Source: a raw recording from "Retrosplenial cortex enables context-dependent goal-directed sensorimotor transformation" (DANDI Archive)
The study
Thirsty head-fixed mice learn to lick for water within 1 s of a 3 ms deflection of one whisker, but only during one of two background noises, which alternate every 20 trials. Licking after a 10 ms tone is always rewarded. The authors ask how context changes cortical activity flow from sensation to movement.

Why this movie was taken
It is one of many task recordings, not chosen for what it shows. Awake female mouse PB176 (line inferred) carries jRGECO1a; brighter means more neuronal population calcium, though blood volume also alters brightness. One panel shows left dorsal cortex by widefield through the skull, as dF/F minus each pixel's 25th percentile, -1.7% (black) to +10.2% (white), without haemodynamic or motion correction. Single cells are unresolved. Anterior is right, lateral up, midline at the bottom; the top right corner is outside the brain and can flicker. Pixels are 27.8 µm before 2x enlargement. Each frame averages 15 raw frames (0.15 s). Brown noise, whisker rewarded: whisker at 2.9 and 14.5 s (first licks ~3.6 and ~15.3 s), tone at 23.6 s (lick ~24.2 s), all followed by water. Other movements are unlisted. Approximate positions (x from left, y from top, %): whisker S1 36,42; whisker S2 34,26; auditory 26,18; tongue/jaw S1 61,41; tongue/jaw M1 74,52; anterolateral motor 80,66; whisker M1/M2 70,81; retrosplenial 43,90.

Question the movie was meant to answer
Does cortical brightness change around whisker, tone and licking events, and if so where and when?

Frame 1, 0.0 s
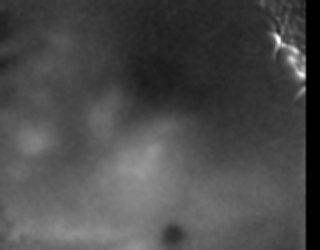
The dorsal cortex of this awake mouse is a linked sheet of sensory and motor areas, and jRGECO1a reports the summed calcium of many neurons in each, including their dendrites and axons. A whisker deflection is known to travel through brainstem and thalamus to contralateral whisker S1 and S2, then to whisker motor cortex. When the mouse has learned that the touch predicts water, activity can recruit anterolateral motor and tongue/jaw areas, which help plan and drive licking (PMC8285666). The experiment asks how background noise gates that route; here brown noise makes the whisker rewarded, and a tone offers an auditory route to the same lick. Each 0.15 s frame is long compared with the first cortical relays, so their order may be blurred.

Nearly 3 s before the first touch, the cortex is already unevenly active. Signal is highest medial to whisker S1, probably in trunk/limb somatosensory and parietal cortex, with weaker patches at the posteromedial edge of whisker S1, in posterior, probably visual, cortex and along retrosplenial and medial frontal cortex. Anterolateral motor cortex shares part of that frontal rise, at about 2% above its low baseline. Tongue/jaw S1 is near baseline and its motor counterpart is low, so the full licking network is not engaged. The pattern could reflect spontaneous activity, unlisted body or whisker movement, or blood volume; one frame cannot separate these.

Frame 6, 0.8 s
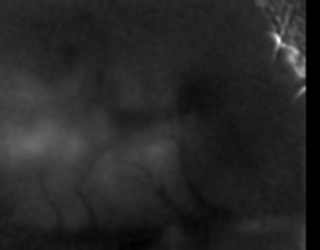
The cortex is leaving its earlier active state without any listed stimulus, and it does so in stages. Signal along retrosplenial and medial frontal cortex falls first, largely within 0.3 s, and anterolateral motor cortex returns to baseline with it. The patch medial to whisker S1 outlasts it to about 0.5 s, then dims, leaving a weak focus in probable limb S1. A faint patch between auditory cortex and whisker S2 comes and goes meanwhile. Probable visual cortex dims at first with the rest, but as the somatosensory patch fades it brightens again and broadens at 0.6-0.8 s, so activity is being redistributed, not only lost.

This sequence would fit the end of a small body movement or a shift in arousal, but neither is visible here. Dark branching vessels emerge over medial cortex, so more blood absorbing light, or slight brain motion, probably contributes to the fall there; the local posterior rise is harder to explain that way. Tongue/jaw areas stay low, with no sign of lick preparation.

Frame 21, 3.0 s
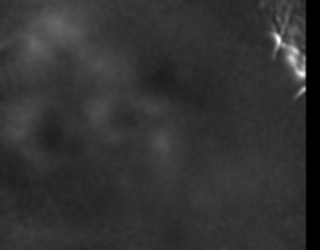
Spontaneous activity keeps moving through sensory cortex right up to the first whisker touch. With no listed stimulus, a patch appears around whisker S1 and S2 at 1.2 s, then narrows toward whisker S1. By 1.7 s a second focus sits near tongue/jaw S1, perhaps driven by small whisker or face movements. The strongest event follows at 2.1-2.2 s medial to whisker S1, in probable limb/trunk cortex, and is gone by 2.7 s, while whisker S1 passes through a minimum at 2.4 s. Posterior, probably visual or parietal, cortex then brightens, and a thin arc of signal borders whisker S1 at 2.7-2.8 s. Such brief, local changes fit shifting neuronal activity better than slow blood volume alone.

The touch at 2.9 s therefore lands on a changing cortex in which whisker S1 is already climbing. At 3.0 s the posterior patch has faded and weak signal lies near auditory cortex, whisker S2, the edge of whisker S1 and limb S1. The S1/S2 part could be an early touch response, but it is no stronger than the spontaneous patches, so this frame cannot establish one. Signal over frontal cortex is only slightly and diffusely raised; no focus marks the licking areas, and the first lick is still about 0.6 s away.

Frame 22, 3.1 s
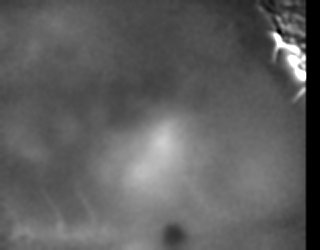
By roughly 0.25-0.4 s after the touch, the cortex shifts into a widespread active state, strongest in body sensorimotor cortex rather than whisker cortex. The weak focus in probable limb S1 grows sharply and joins a second, posteromedial one; these probably represent forelimb and hindlimb or trunk. The mouse may be bracing or shifting its body in response to the touch, but a spontaneous event like that at 2.2 s remains possible. In a delayed-lick version of the whisker task, limb/trunk areas also join the widespread activity that follows the touch in trained mice (PMC8285666). Whisker S1 and S2 form no distinct peak, so this frame still shows no clear local touch response; a brief one could be hidden by averaging.

A broad, weaker rise now covers frontal cortex around anterolateral motor cortex, about 0.5 s before the first lick. This could be early recruitment toward licking, though tongue/jaw S1 shows no separate focus. Sharp vessel outlines along retrosplenial cortex suggest slight brain motion, which may add to the general rise but poorly explains the smooth limb foci.

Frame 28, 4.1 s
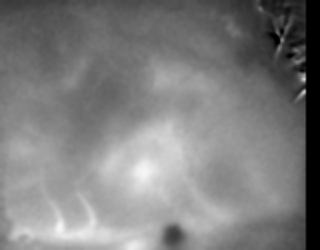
The cortex now recruits its licking network before the first lick, then enters a broader active state once licking and reward begin. By 3.3 s, an arc of signal runs from orofacial S1, just posterolateral to tongue/jaw S1, toward tongue/jaw M1 and anterolateral motor cortex. The frontal end was already half-raised at 3.1 s and the orofacial end follows within about 0.2 s. The arc strengthens through 3.6 s, when the first lick occurs. Its early part supports the suggested lick preparation, although unseen jaw movement could also drive it; its later growth probably includes tongue and jaw feedback.

The paired limb foci persist to 3.5 s, then merge into a wider limb/trunk field that peaks at 3.9 s, perhaps as the mouse adjusts its posture to drink. Whisker S1 remains comparatively low, so a local touch response is still not evident. Retrosplenial and medial frontal cortex, which had risen at 3.1 s, sag by 3.4 s and then surge to about 7% and 6% at 3.9 s, with posterior cortex joining; this second rise, 0.2-0.4 s after the first lick, would fit movement, reward or arousal. Bright vessel outlines there mean that brain motion or blood-volume change probably contributes.

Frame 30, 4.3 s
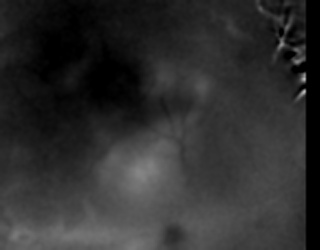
The cortex drops out of the broad active state within about 0.3 s, some 0.7 s after the first lick. The fall is similar in size across frontal, sensory and medial areas, so it probably reflects the end of a shared drive, such as movement or arousal, more than local switching-off. The limb/trunk field falls too but still stands out, as do two small foci in orofacial S1 just lateral to tongue/jaw S1, perhaps carrying continued posture and mouth feedback. Tongue/jaw M1 and anterolateral motor cortex lose their distinct arc.

Whisker S1, S2 and auditory cortex, already the least active, sink to the bottom of the display range. Inhibition or reduced input could contribute, but dark vessels now emerging between limb and tongue/jaw S1 suggest added absorption by blood or slight motion. So rapid a fall across the sheet would be fast for jRGECO1a decay or blood volume alone, so a mixture is likely, and active suppression of whisker cortex cannot be concluded.

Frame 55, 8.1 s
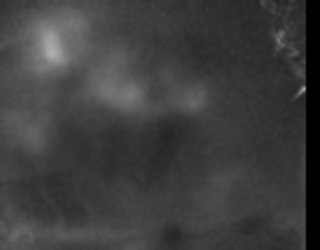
The cortex finishes its post-reward decline and returns to patchy sensory activity with no listed stimulus. The limb/trunk field is gone by 4.8 s, but a weaker limb focus and an orofacial focus come back together at 5.8-6.0 s, perhaps with further drinking or grooming-like movement. Retrosplenial signal stays raised to about 7.2 s. Whisker cortex climbs back over about 2 s; vessel outlines, bright from 5.4 to 6.8 s and strongest about 2.1 s after the first lick, mean that shifting blood volume or slight motion probably contributes to this slow phase.

Local events then follow faster. Signal appears near tongue/jaw S1 at 6.2-6.3 s, as bands around whisker S1 at 6.6-6.9 s, then as one strong whisker S1 patch by 7.2 s, perhaps from whisking or mouth movement. The patch persists with a brief dip while limb/trunk cortex darkens at 7.8 s. By 8.1 s a compact focus switches on just posterior to the marked auditory site, probably in auditory or adjoining temporal cortex, while whisker and tongue/jaw S1 stay active. No tone is listed, so it may be spontaneous or reflect an unlisted sound. Frontal licking areas show no focus, so nothing suggests a planned lick.

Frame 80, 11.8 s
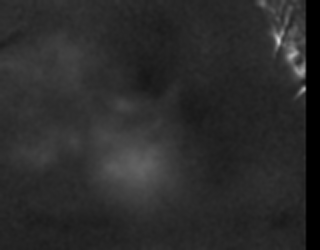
The cortex is running a repeated spontaneous sequence, with activity in lateral sensory areas giving way to limb/trunk cortex. Limb/trunk signal appears at 8.2 s while the auditory/temporal focus is still strong, then peaks at 8.7 s as the foci at auditory/temporal cortex, whisker S1 and tongue/jaw S1 fade, and it is nearly gone by 9.3 s. The auditory/temporal focus returns in nearly the same place by 10.2 s and lasts to 10.8 s, beside a whisker S1 patch; a weaker but similarly slanted limb/trunk field starts at 10.8 s, peaks at 11.5 s and is fading at 11.8 s.

Recurring fields like these could reflect reuse of fixed connections within and between areas. Repeated whisker and body movements are an alternative, and contrast outside the brain jumps in the same frame as the second limb/trunk field appears, which favours a body movement then. Two cycles do not show that one area drives the next.

Between cycles most of the sheet darkens, including a compact minimum in orofacial S1 at 9.9 s; reduced input, inhibition or extra blood absorption could explain this. Frontal licking areas show only a brief general rise at 8.4-8.6 s and no distinct lasting focus, so body-cortex activity alone need not mean lick preparation.

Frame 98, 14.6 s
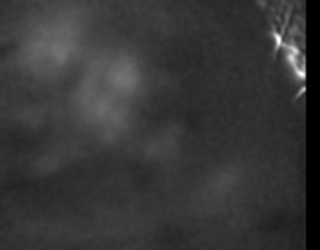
By 14.6 s, just after the second touch at 14.5 s, the cortex holds a pattern that fits the whisker route better than the first trial did. Signal newly rises at the anterior edge of whisker S1 and S2, and a weak patch lies in frontal cortex just lateral to whisker M1/M2, between it and anterolateral motor cortex. This is probably an early touch response: in another recording of this mouse, a touch is followed by new foci at almost the same S1/S2 and frontal sites. Whisker S1 was already active in a stronger, more posterior band at 14.0-14.1 s, so size alone does not mark the response, and ongoing activity or whisking may contribute. Tongue/jaw S1 shows no focus, and the first lick is still about 0.7 s away.

Beforehand, the limb/trunk field vanished by 12.3 s, and its territory was among the darkest at 12.8-13.2 s, while probable visual and auditory/temporal cortex rose. The auditory/temporal focus then faded by 14.1 s, began to return at 14.4 s and is strong again at 14.6 s with no listed tone. No strong limb/trunk field followed its 13.2 s appearance, which weakens the repeating sequence I suggested earlier.

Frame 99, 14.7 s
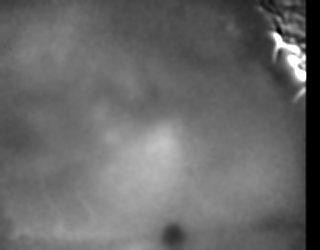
By roughly 0.2-0.35 s after the second touch, the cortex jumps from a local whisker pattern to a widespread active state, led by limb/trunk cortex. That field was among the darkest areas before the touch, yet now forms one broad patch, with its peak in probable forelimb S1. The 3.1 s frame showed much the same response at a similar delay, so a touch-triggered body movement or arousal change now looks more likely than the spontaneous event I kept open then.

Whisker S1 and S2 brighten much less than their surroundings and lose their distinct focus; the earlier whisker response may be fading beneath the shared rise. Frontal cortex around anterolateral motor cortex also rises broadly, about 0.6 s before the first lick, which could be early lick planning. Tongue/jaw S1 shows no focus, so mouth feedback is unlikely yet.

So abrupt a rise is too fast for blood volume alone, but stronger edge contrast outside the brain suggests motion contributes.

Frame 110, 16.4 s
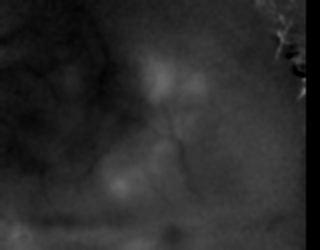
The cortex repeats the first rewarded trial's sequence, from recruiting its licking network to a sudden collapse of activity. Probable forelimb S1 sharpens into a strong focus by 15.0 s, while frontal cortex around anterolateral motor cortex stays raised. By the first lick at about 15.3 s, an arc joins orofacial S1 to tongue/jaw M1 and anterolateral motor cortex. It probably mixes motor drive with mouth feedback.

The arc stops growing as the limb peak moves posteromedially by 15.6 s, probably toward hindlimb/trunk cortex; a changing posture during drinking could explain this. At 15.9 s the whole sheet reaches a second peak, about 0.6 s after the first lick, with forelimb S1 strongest and retrosplenial cortex brightening again, much as at 3.9 s. At 16.1 s the limb field still reaches the medial edge of tongue/jaw S1, while whisker and auditory cortex have dimmed to near baseline.

By 16.4 s nearly everything has fallen, leaving two orofacial foci and a small limb/trunk focus, much as at 4.3 s. This recurrence favours a behaviour-linked state ending over chance, although emerging dark vessels suggest blood absorption or motion adds to the drop. The areas start falling together; limb cortex lasts longest largely because it stood highest.

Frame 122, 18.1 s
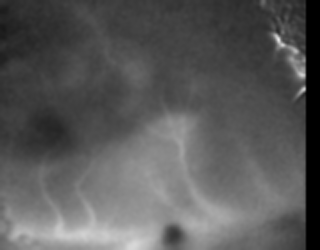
The cortex passes through a quiet phase after the reward, then abruptly re-enters a limb/trunk-centred state with no listed stimulus. The limb focus is gone by 17.0 s, while the anterior orofacial focus lasts longest, perhaps because mouth feedback continues. A faint slanted limb band at 17.2 s soon fades, and whisker and posterior cortex stay very low to 17.6 s.

Meanwhile, vessels running toward the midline brighten from about 17.0 s to a high level by 17.9 s, about 2.5 s after the first lick and close to the delay in the first trial. This slow phase is probably vascular, perhaps better-oxygenated blood filling draining veins and absorbing less light, so the raised retrosplenial signal in both trials may be partly blood.

At 18.1 s the limb/trunk field rises sharply within a single 0.15 s frame, filling tissue between vessels and stopping at whisker cortex. Retrosplenial cortex jumps almost as much, and contrast outside the brain rises, so motion probably adds to a body movement's signal; the field's speed and lateral boundary still favour neuronal activity. A compact minimum in probable visual cortex persists, weaker than at 17.9 s; local inhibition or blood absorption could explain it.

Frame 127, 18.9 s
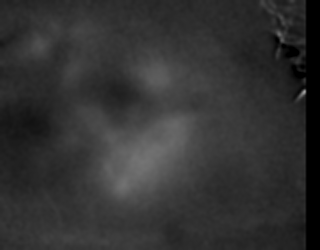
The cortex narrows its broad medial activity to a slanted limb/trunk band, which brightens again to a peak at 18.6 s, then fades by 18.9 s. The band runs from probable forelimb S1 to a posteromedial focus in probable hindlimb/trunk cortex. It outlasts the vessels and midline signal, which supports a local neuronal source, perhaps a body movement ending.

The vessels fade sharply by 18.5 s, partly return at 18.6 s, then nearly vanish. Such rapid reversals fit brain motion better than slow draining of oxygenated blood, so my vascular explanation at 18.1 s was probably incomplete.

Orofacial S1, between whisker and tongue/jaw S1, gains a focus at 18.5-18.6 s that remains weakly at 18.9 s, perhaps with face movement. Whisker S1 itself ends as a compact minimum, which could reflect inhibition, reduced input or blood absorption. A faint auditory/temporal focus appears last, before any listed tone. Frontal licking areas show no focus, so lick preparation is not evident.

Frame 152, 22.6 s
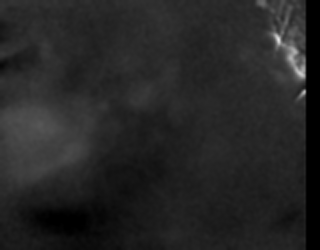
The cortex alternates between lateral sensory and limb/trunk activity, then moves into a posterior state, all with no listed stimulus. The orofacial focus and the limb/trunk band are both gone by 19.1-19.2 s, when only the auditory/temporal focus stands out. A new patch then forms over the anterolateral part of whisker S1 at 19.4-19.5 s, while limb/trunk cortex turns dark. From 19.7 s this reverses: limb/trunk signal appears and is strong by 20.0 s, and by 20.1 s a slanted focus lies near auditory cortex and whisker S2. This return from lateral to limb activity partly revives the repeating motif I doubted at 14.6 s, though alternating face and body movements could also produce it.

The field stays strong to about 21.2 s, perhaps with several body parts represented, while most of whisker S1 stays low. At 21.2 s probable visual and neighbouring posterior cortex brightens abruptly beside it, then both shrink and the limb field is gone by 22.6 s. Vessels and midline turn dark from 20.9 s while the limb field is still high, so blood or motion affects the medial signal without controlling the field. Probable visual cortex holds the main signal at 22.6 s, beside a dark posteromedial zone. Frontal licking areas show no clear focus about 1 s before the tone.

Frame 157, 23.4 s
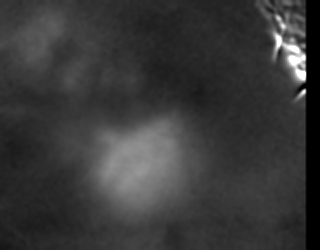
The cortex runs its lateral-to-limb sequence again before any listed tone, and here the handover is clearly resolved. As probable visual cortex fades, auditory/temporal cortex brightens abruptly by 22.9 s as two merged foci, holds to 23.1 s and then declines. The limb/trunk field appears only at 23.3 s, first strongest in its probable forelimb lobe, then brightens across its whole extent by 23.4 s. This strengthens the case for a recurring motif, though not for one area driving the next.

The auditory/temporal activity comes about 0.7 s before the tone, so the tone cannot have caused it; an unlisted sound or spontaneous activity could. Edge contrast outside the brain rises with the limb field, so a body movement may drive or accompany it, while the field's sharp, local rise favours neurons over blood volume.

Whisker S1 stays weak, and frontal licking areas show no focus, so the tone will arrive on an already active body cortex without evident lick preparation.

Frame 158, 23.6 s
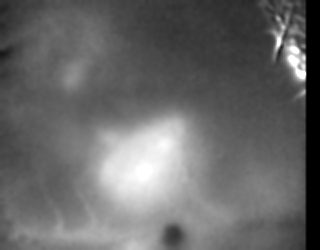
The cortex amplifies the limb/trunk state it had already entered, rather than clearly starting a new response to the tone. In one 0.15 s step the field's signal roughly doubles inside almost the same outline, with peaks in probable hindlimb/trunk cortex and, weaker, in probable forelimb S1. Since the rise began before the tone and this frame overlaps its onset, a growing body movement is a likely source, with the tone perhaps adding to it. It also shows that limb activation can begin before a cue, which weakens the touch-triggered reading I favoured at 14.7 s.

A small focus persists just posterior to whisker S2, near auditory cortex. It was present faintly before, so it is not clear evidence of a tone response. Frontal cortex near anterolateral motor cortex rises broadly, by about as much as the sheet as a whole, some 0.6 s before the lick, while tongue/jaw areas show no focus.

The rest of the sheet rises too, most of all along the midline, where bright vessels suggest motion or blood contributes.

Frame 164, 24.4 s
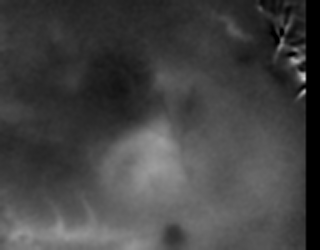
The cortex recruits its licking network between tone and lick, then loses much of the widespread active state as licking starts. A focus near anterolateral motor cortex sharpens at 23.7 s, about 0.1-0.25 s after the tone, from a rise already present at 23.6 s; orofacial S1 follows at 23.9 s, and an arc links it with tongue/jaw M1 by 24.0 s. Frontal activity leads orofacial activity by just under 0.2 s, which supports lick preparation, although the ongoing body movement could contribute. Auditory cortex and whisker S2 brighten only modestly at 23.7 s, so a tone response is possible but not separable from the shared rise.

The limb/trunk field saturates the display until 24.0 s, then shrinks to two foci and a dim remnant. Around the lick at 24.2 s, whisker and posterior cortex fall sharply, while frontal cortex fades less. The fall comes earlier relative to the first lick than in the two whisker trials. A change in body movement could drive it, with blood absorption probably adding; whether the active state has truly ended is not yet clear.

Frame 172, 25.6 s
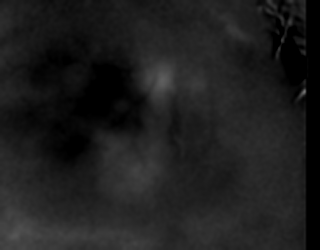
The cortex re-enters its post-lick active state before finally leaving it, so the fall at 24.2-24.4 s was only a dip. Probable forelimb S1 leads the rebound at 24.6 s, together with a bright midline, while whisker S1 stays at its minimum. By 24.9 s frontal, orofacial and posterior cortex have all risen, and the limb peak has moved posteromedially, much as at 15.6 s, probably with a changing drinking posture.

Most of the sheet then falls together by 25.1 s. Lateral cortex, which had stood lowest, drops below baseline, leaving foci in orofacial S1 and posterior to whisker S2. The midline flares once more at 25.2 s while the cortex beside it does not, then vanishes by 25.5 s, so motion or blood probably drives that swing. The limb field contracts and the rest of the sheet empties by 25.6 s. Orofacial S1 outlasts it, with a weaker neighbour, perhaps carrying mouth feedback.

The lasting collapse comes 0.8-1.4 s after the lick, near the second trial's timing, which keeps a link to drinking possible; inhibition of whisker cortex remains unproven.

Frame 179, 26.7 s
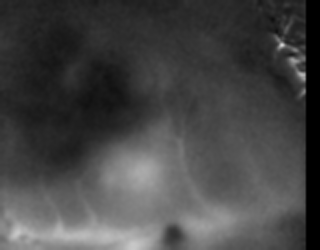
The cortex completes its post-lick collapse, then abruptly re-enters a limb-centred state with no listed stimulus, much as at 18.1 s. The orofacial and limb foci are gone by 25.8 s, so any mouth or posture feedback has probably waned. The whisker S1 minimum spreads to 25.9 s, then limb cortex darkens too by 26.1 s; reduced input, inhibition or blood absorption could all contribute.

Between 26.1 and 26.4 s most of the sheet rises together. A local peak then sharpens in probable limb S1 by 26.6 s and widens by 26.7 s, while a faint orofacial focus comes and goes and whisker S1 stays low. This local growth favours neuronal activity, perhaps accompanying a body movement. No lateral sensory focus preceded it, so limb cortex can switch on without the lateral stage seen in earlier cycles.

Vessels begin brightening from 25.8 s while the contrast outside the brain is steady, and reach a maximum about 2.2 s after the first lick, as in both earlier trials. That repeated delay partly restores my slow vascular explanation. The later jump at the midline comes with changed outside contrast, which suggests added motion.

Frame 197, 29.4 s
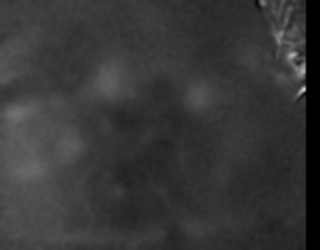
The cortex sustains a limb/trunk state for about 2 s with no listed stimulus, then hands activity to visual and face/whisker areas. By 27.2 s the limb focus has grown into the familiar slanted field from probable forelimb S1 to hindlimb/trunk cortex; it stays strong from 27.5 s and peaks at 28.2 s. The midline and vessel signal drops, returns and fades again meanwhile, so motion probably drives those swings, while the field's steadier growth favours neurons, perhaps during a prolonged body movement.

Posterior, probably visual, cortex brightens abruptly as the field peaks at 28.2 s. The forelimb lobe then fades first, by 28.5 s, and the posteromedial part lasts longest. A focus just posterior to whisker S2 is present throughout 27.6-28.5 s, so lateral and limb activity can overlap rather than strictly alternate. As the field collapses, whisker S1 gains a focus at 28.9 s that matches the fading limb field in strength. By 29.4 s activity lies between whisker S1 and S2, at tongue/jaw S1 and in several patches of probable visual cortex, perhaps with whisking or face movement. Frontal licking areas show no focus, so tongue/jaw S1 activity alone does not indicate a planned lick.

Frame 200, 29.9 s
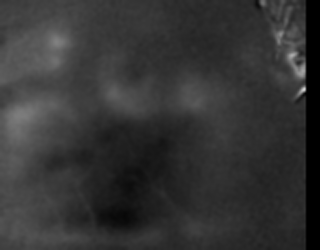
The cortex moves fully into its lateral sensory state while limb/trunk cortex goes quiet, again with no listed stimulus. Whisker S1 activity shifts within the area: the focus toward S2 fades, one appears at the anteromedial edge by 29.7 s, and by 29.9 s a slanted band spans the area. Tongue/jaw S1 peaks at 29.6 s and stays active, so whisking with face movement could drive both, though spontaneous activity is possible. Auditory/temporal cortex switches on abruptly at 29.7 s with two main foci. They lie closer to the sites seen near 10.7 and 13.2 s than to the pair at 22.9 s, so the same region is active without a tone but not in one fixed pattern. Visual activity contracts toward its lateral part.

Meanwhile a minimum forms at 29.6 s beside retrosplenial cortex, then spreads through limb/trunk territory by 29.9 s. Steady contrast outside the brain argues against motion; reduced input, inhibition or blood absorption remain possible. Frontal licking areas show no focus, so orofacial activity again occurs without evident lick preparation.

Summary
The dorsal cortex of this mouse acts as linked sensory and motor areas sharing two kinds of activity: local foci and sheet-wide rises and falls. Without listed stimuli, lateral sensory patches (auditory/temporal, whisker S1, orofacial) often gave way to a slanted limb/trunk field, for example at 8.1-8.7, 10.7-11.5, 19.2-20.1 and 22.9-23.4 s, but limb activity also began without a clear lateral stage (5.8, 18.1, 26.4 s) and the two sometimes overlapped. By about 0.2-0.4 s after each whisker touch (3.1 and 14.7 s), limb/trunk cortex was the strongest part of a widespread rise. Before the tone the same field had already begun rising at 23.3 s. Frontal cortex rose first and orofacial cortex followed within about 0.2 s, forming an arc by the first licks (3.3-3.6, by 15.3, 23.7-24.0 s), probably mixing motor drive with mouth feedback. The sheet peaked again 0.2-0.7 s after the first lick (3.9, 15.9, 24.8 s), then collapsed, leaving orofacial and limb/trunk foci (4.3, 16.4, 25.6 s); the tone trial dipped before this rebound. Vessels then brightened slowly, peaking about 2-3 s after each first lick. Body movement or arousal probably drives much of the shared activity, while blood volume and brain motion add to it.

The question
The movie answers this partly. Brightness clearly changes around all three events: limb/trunk cortex and then the sheet rise by 3.1 and 14.7 s, a frontal-orofacial arc forms by licking (3.6, 15.3, 24.0 s), and most of the sheet falls by 4.3, 16.4 and 25.6 s. A local touch response is probable only at 14.6 s, at the anterior edge of whisker S1/S2 with a frontal patch beside whisker motor cortex; a touch in another recording of this mouse is followed by foci at nearly the same sites. It is not evident at 3.0-3.1 s. No separable auditory response to the tone appears at 23.6-23.7 s. The limb/trunk field is probably largely neuronal, because a recording from a calcium-insensitive mouse shows vessel and midline brightening with licking but no such field. Its behavioural cause remains unresolved, because similar fields occur without stimuli, movement is unlisted, and haemodynamics and motion are uncorrected. Three rewarded trials in one noise cannot test context.

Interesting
First, lateral sensory foci often precede the limb/trunk field. This could be a recurring cortical motif, alternating face and body movements, or chance, since lateral activity is common. About five of eight unprompted limb onsets had a lateral stage, and lagged correlation outside the trials shows no consistent lead, so I have only moderate confidence that the order is real. Face and body video with lagged regression over a whole session, then silencing lateral cortex, would test it.

Second, auditory/temporal cortex switches on abruptly without a listed tone (8.1, 10.2, 13.2, 22.9 and 29.7 s), in one region but with varying foci. It could be spontaneous activity of overlapping local circuits, or a response to unlisted sounds or movement. I am confident it occurs and unsure why; sound recording and tone mapping in the same mouse would help.

Third, whisker cortex sinks lowest after licking begins (4.3-4.8, 16.4-16.7, 24.4-26.1 s), while orofacial foci outlast the collapse. This could be suppression of touch signals during drinking, reduced whisking, blood absorption or motion. The calcium-insensitive mouse also shows lateral cortex, including whisker S2, falling by about 2-4% around licking, and whisker S1 by about 1%, though stray light may add to that. I have moderate confidence in the pattern and low confidence in suppression. Haemodynamic correction, whisker video, free-water licks and interneuron imaging would separate these.

